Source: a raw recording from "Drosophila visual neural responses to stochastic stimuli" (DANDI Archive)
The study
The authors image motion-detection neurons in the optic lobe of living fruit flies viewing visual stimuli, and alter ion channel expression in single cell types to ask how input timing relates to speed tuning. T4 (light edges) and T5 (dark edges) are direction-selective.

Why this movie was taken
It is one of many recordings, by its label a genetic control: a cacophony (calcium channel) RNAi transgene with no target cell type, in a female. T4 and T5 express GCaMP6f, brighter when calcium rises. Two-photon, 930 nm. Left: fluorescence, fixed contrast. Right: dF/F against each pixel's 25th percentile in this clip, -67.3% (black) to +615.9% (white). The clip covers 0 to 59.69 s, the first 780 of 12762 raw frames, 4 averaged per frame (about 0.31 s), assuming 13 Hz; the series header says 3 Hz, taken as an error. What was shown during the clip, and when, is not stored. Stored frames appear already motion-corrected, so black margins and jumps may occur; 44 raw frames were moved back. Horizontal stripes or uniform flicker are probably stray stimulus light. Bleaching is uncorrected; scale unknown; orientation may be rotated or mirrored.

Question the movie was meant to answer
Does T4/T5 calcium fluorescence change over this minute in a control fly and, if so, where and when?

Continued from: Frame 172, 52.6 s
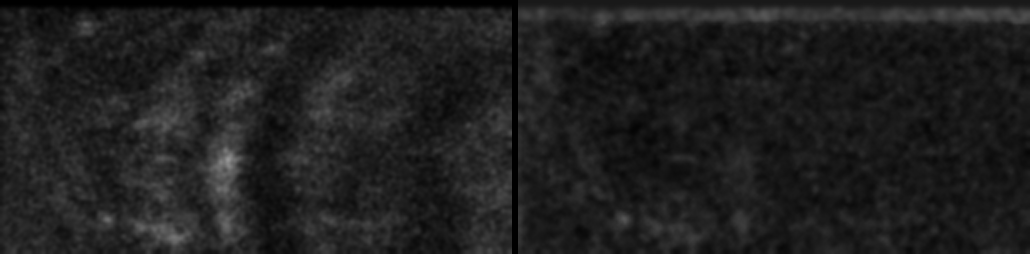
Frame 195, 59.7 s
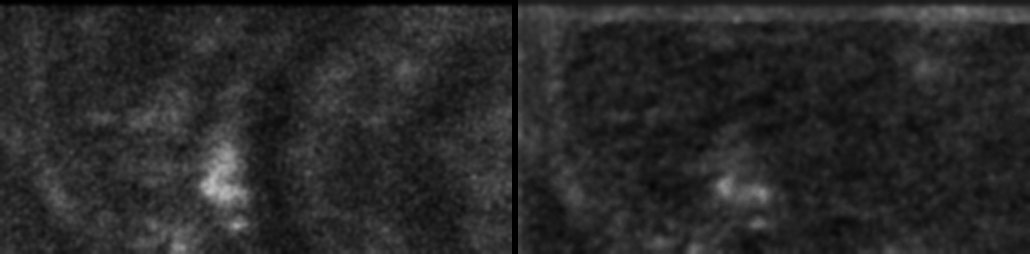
T4 and T5 neurons stay at rest for about five seconds, then begin a fifth calcium response as the clip ends. From 52.6 to 57.2 s the band dims slightly and dF/F stays flat. A cluster at the tissue edge opposite the landmark spot brightens at 57.8 s, and by 58.5 s GCaMP6f is bright in a kinked stretch of band beside the gap toward that end; a small spot beyond the gap rises weakly. By 59.7 s the cluster has faded while the band stretch stays active, with no clear sweep.

Curved processes come into view along the outer margin at the same time, so the focal plane probably moved. Even so, the same kinked stretch, edge cluster and patch beyond the gap lit up together at about 9 s, some 49 s earlier. The kink is therefore probably a real set of neurites, and the repeat favours calcium entry driven by a recurring stimulus. The diffuse background, probably stray stimulus light, is rising now as it was then.

Over the minute, this control fly shows local calcium responses lasting a few seconds between spells near rest. Four sweeps travel along the tissue, two in each direction, in step with rising and falling background light. Retinotopic motion drive predicts such order, but the stored stimulus is needed to test it.

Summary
T4 and T5 neurons compare the timing of inputs from neighbouring points in visual space, T4 for light edges and T5 for dark edges (PMC7655108). Motion in a cell's preferred direction depolarises it, calcium enters through voltage-gated channels and GCaMP6f brightens. In this control the cacophony RNAi has no target cell type, so channel function should be intact.

The neurons began near rest. A first weak response at 8.6 to 9.8 s led into a strong one at 11.7 to 13.8 s, which travelled away from the landmark spot and left a tail until about 17 s. A similar sweep followed at 24.3 to 27.4 s and faded slowly until about 29.5 s. From 33.2 to 34.8 s activity beyond the gap again moved away from the landmark spot while spots beside the band lit up in place; the band then took over and carried activity the opposite way until 36.3 s. A fourth response at 46.5 to 48.9 s also moved toward the landmark spot, on both sides of the gap. A fifth, from 57.8 s, repeated the pattern of 8.6 to 9.8 s. Calcium returned near rest between the main responses, apart from small flares.

A diffuse background, probably stray stimulus light, rose from about 8 s, fell from about 22 s, rose from about 33 s, fell from about 48 s and rose again at the end, with similar timing in four other flies of the study. Moving light and dark edges are the likely drive, but the stimulus is not stored.

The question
The movie answers this for the calcium signal. T4/T5 fluorescence clearly changes: GCaMP6f is near rest at 0.0 s, then rises strongly at 12.3 to 13.2, 25.5, 34.2 to 35.4 and 47.1 s. The changes are local, in neurites beside the band, in the band itself and in patches across the gap. The frames at 13.2 and 34.2 s show this best; 0.0 s shows the resting state and 36.9 s the near-rest after a response, with small residual signals. Exact shapes, onsets and decays are less certain, because the brain slips and focus probably changes, as at 15.1, 30.8 and 36.3 s, and the stray light adds a slow uniform offset that is not calcium. The main sweeps far exceed the measured slips, so movement does not explain them. The frames suggest but cannot prove which edge caused each response; they cannot separate T4 from T5 by label, or test any effect of the RNAi.

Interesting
1. Activity travelled away from the landmark spot in the first two sweeps, mainly in neurites beside the band, and toward it later, mainly in the band, always at about a quarter to a third of the imaged length per second. These could be lobula plate layers with opposite direction preferences, which neighbouring layers have in other work (PMC5582866). Confidence is moderate for the reversal and low to moderate for the layers. Align the recording to stimulus times, map each region's direction tuning and identify the layers in a z-stack.

2. Tissue across the gap usually rose with the band side, but led by about half a second at 46.5 s, and at 33.2 to 34.8 s it carried a sweep away from the landmark spot just before the band carried one back. Both may receive drive from the same part of visual space, with different receptive field positions, directions or edge polarities. Confidence is moderate for the co-activation and low for the cause. Map receptive fields with light and dark edges, using separate T4 and T5 driver lines.

3. The responses follow the background light: the first, third and fifth came with rising light, the second with falling light and the fourth at the onset of a fall, and the pattern of 8.6 to 9.8 s recurred about 49 s later. This suggests a repeating stimulus, with T4 answering the rises and T5 the falls. Confidence is moderate for the stimulus link and low for the cell types. Compare with stimulus logs, record in T4-only and T5-only lines, and add a calcium-insensitive red marker to measure movement.

